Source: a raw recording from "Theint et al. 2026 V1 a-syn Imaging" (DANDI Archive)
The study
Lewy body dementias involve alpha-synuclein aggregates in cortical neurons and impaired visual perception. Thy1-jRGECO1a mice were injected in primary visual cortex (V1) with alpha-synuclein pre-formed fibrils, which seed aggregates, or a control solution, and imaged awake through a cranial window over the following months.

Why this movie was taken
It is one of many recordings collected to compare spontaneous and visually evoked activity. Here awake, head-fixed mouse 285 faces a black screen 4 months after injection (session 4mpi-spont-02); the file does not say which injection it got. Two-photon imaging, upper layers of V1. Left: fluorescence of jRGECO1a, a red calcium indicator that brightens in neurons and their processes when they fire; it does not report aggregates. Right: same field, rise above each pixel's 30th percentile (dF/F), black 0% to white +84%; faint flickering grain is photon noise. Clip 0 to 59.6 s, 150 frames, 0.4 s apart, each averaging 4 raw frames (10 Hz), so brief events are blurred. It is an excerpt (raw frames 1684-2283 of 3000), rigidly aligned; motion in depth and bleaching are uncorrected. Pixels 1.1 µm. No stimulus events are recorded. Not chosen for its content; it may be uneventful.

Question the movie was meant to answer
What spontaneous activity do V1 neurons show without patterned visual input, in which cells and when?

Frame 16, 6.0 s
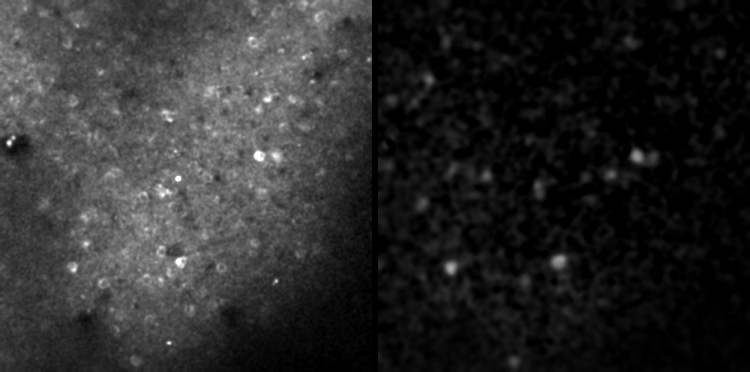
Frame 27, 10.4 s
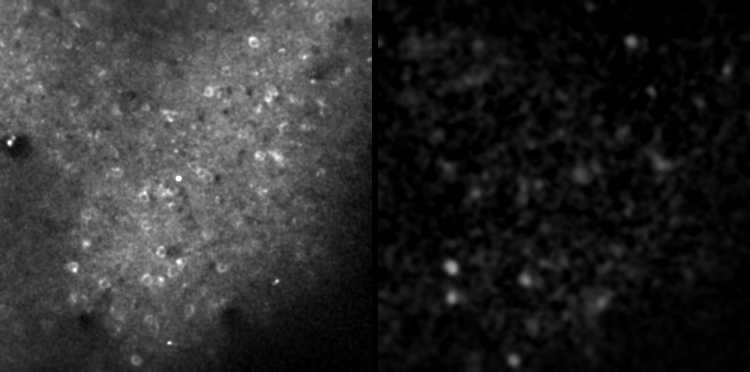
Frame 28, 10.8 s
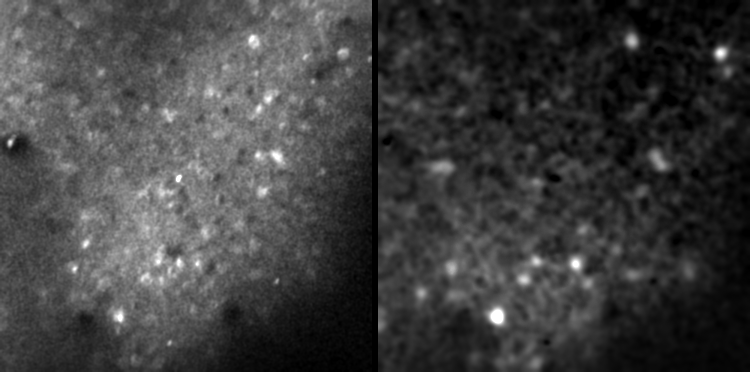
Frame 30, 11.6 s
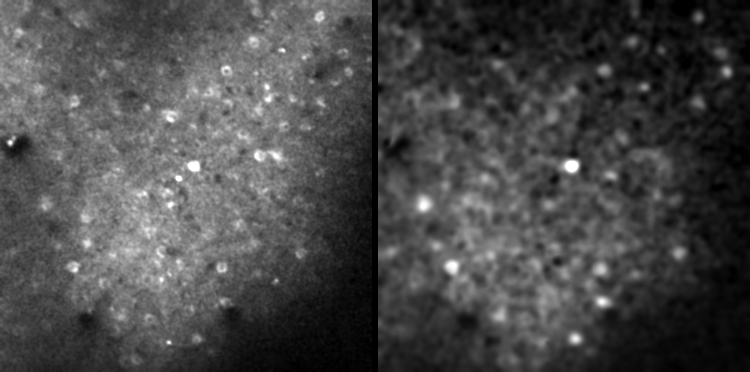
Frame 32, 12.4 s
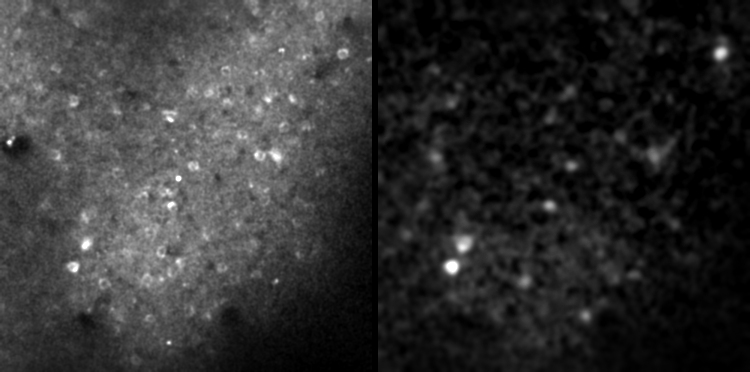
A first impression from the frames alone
A distant soma appears active only when the flank soma is also raised. Seen: in the sampled close-ups the gap-side soma is clear at 6.0, 20.0, 20.4, 21.6, 38.8 and 40.8 s. The flank soma is raised in each of these, though only weakly at 40.8 s. The reverse fails: the flank soma is strong without it at 12.4, 15.2, 28.8, 46.4 and 56.8 s. Neuropil is low at 6.0, 21.6 and 40.8 s, so broad drive alone does not explain the overlap. Inference: the gap-side cell may need input that includes the flank cell or its ensemble, a nested rather than symmetric relation. The notes treat these cells separately and compare the gap-side soma only with its immediate neighbour.

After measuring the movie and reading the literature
A quiet neuron fired inside a busy neuron's periods
In one minute of recording, all five clear bursts of a rarely active visual-cortex neuron fell while a much busier neuron was also raised, but the busy neuron covers six other rare cells and ten other cells cover the rare one, so ordinary co-activity between cells with unequal rates is enough and no dependence was shown.

The tests that would settle this cannot be run: the full recording at 10 Hz, behaviour, and perturbation of either cell. Necessity and cause are untested.

The observation is right. One soma beside a dark gap is active rarely, another on the lower left often. In 9 of 9 frames, forming 5 epochs, in which the rare cell exceeds 0.35 dF/F, the busy cell is above 0.25, a level it holds in 41% of frames; 0 of 131 circular shifts match this. The five busy-alone frames also hold.

Several measurements weaken it. Small rare-cell peaks at 8.8, 17.2 and 24.0 s have a silent partner, and 13 of 23 busy-cell peaks have a modest rise in the rare cell. Rate-matched overlap shows no excess and the top nine frames of each are disjoint. The rare cell stays up at 41.2-41.6 s after its partner has fallen, perhaps indicator decay. The first half alone gives p 0.095.

The relation is not exclusive. Seven of 30 rare cells are nested in this busy cell, 0.5 expected, and ten of 143 other cells contain every rare-cell epoch at equal occupancy. The busy cell follows the population median (r 0.58). Removing the population, with the tested cell left out, abolishes full nesting in the other six; removing a time-shifted population does not.

One result goes against a population-only account: the gap-side cell alone stays nested after that removal. But one of 30 is what chance allows (0.47 expected, family p 0.40), and the pair was chosen after viewing. Shared subset input and selection remain open; a directed dependence has no positive evidence. That one cell covers the other is expected when one is about seven times more often above threshold.

Could processing produce it? Projection does not apply, as one plane was imaged. Neuropil, local specks and plane match do not follow the rare cell, though slight depth motion in the busy cell is not excluded. Averaging to 0.4 s hides order and can merge nearby events; coarser bins weaken the effect (80%, then 75%, p 0.06 and 0.17). The excerpt is 600 of 3000 raw frames, so it could have caught a favourable minute.

The pair could not be found in other movies. Generic nesting appeared in one of four opened, two informative. The nearest paper opened, PMC8376248, tests pair co-activity in spontaneous mouse V1 with circular shifts; what is left as new is one more pair. The source paper could not be read. The finding is ordinary.

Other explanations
1) Shared subset input or common ensemble for gap and flank beyond the population: about 35% (part of the 85%). For: nesting survives leave-out population removal, zero-lag coupling, rank 4 of 144 among flank partners. Against: no family-wise significance, 5-6 epochs, post hoc pair, several cells closer to each, first half alone p 0.095.
2) Chance overlap made prominent by selection: about 35% (also part of the 85%). For: a shifted flank trace fully contains at least one rare cell 44% of the time. Against: 0 of 131 shifts for this pair, and 7 nested cells in all exceed shifts.
3) Population fluctuation alone for this pair: about 15% (also part of the 85%). For: it explains the other 6 nested cells. Against: the leave-out test.
4) The gap soma needs input from the flank soma: about 3%. For: no gap peak >0.2 with a silent flank. Against: smaller peaks with a silent flank, 10 other cells equally 'needed', no lead, no rate-matched excess. Needs perturbation; cannot be run.
5) Neuropil, depth motion, smoothing: about 5%; a check is mostly against it.
Remaining about 7% unassigned.

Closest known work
PMC8376248 (opened; nearest): awake mouse V1 layer 2/3, spontaneous and evoked; significant pair co-activity defined by 1000 circular shifts. Same: pair co-activity beyond shifts in spontaneous V1. Differs: GCaMP6, symmetric measure, many pairs, weeks. Left as new: nothing beyond one more pair, with an asymmetry that unequal rates produce.
PMC8643497 (opened): fibril-seeded mice, S1; pair correlations against shifts, raised during whisking, not when stationary. Differs: area, seeding site, no directed measure.
PMC6450901 (opened): strongly and weakly population-coupled neurons coexist in rat motor cortex; discusses Okun 2015 in visual cortex. Differs: area, spikes.
PMC4725109 (opened): V1 pair correlations in anesthetised cat, with firing rate among the factors. Differs: species, anesthesia.
PMC13171287 (not opened; abstract): population coupling and cortical state in macaque V1/V4.

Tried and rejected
Rate-matched overlap: no excess. Lag: zero only, also after removing indicator decay (r 0.42-0.43). My earlier statement that population fluctuation explains the pair was narrowed: it holds for 6 of 7 nested cells, not for the gap soma. My earlier 'seven to one' test included each tested cell in the population mean; redone with it left out, same count. My earlier '11 of 144 other cells' included the flank; it is 10 others. The a check 'exp' values sum p over selected pairs and are not valid expectations; a check replaces them. Positive control: the shift test finds nesting for a second busy cell here (3 of 29, p 0.008) and none in rec_16235852. Not run: 10 Hz raw traces, all 3000 frames, behaviour, perturbation. Automatic ROIs from the dF/F panel are uncurated; some may be processes.

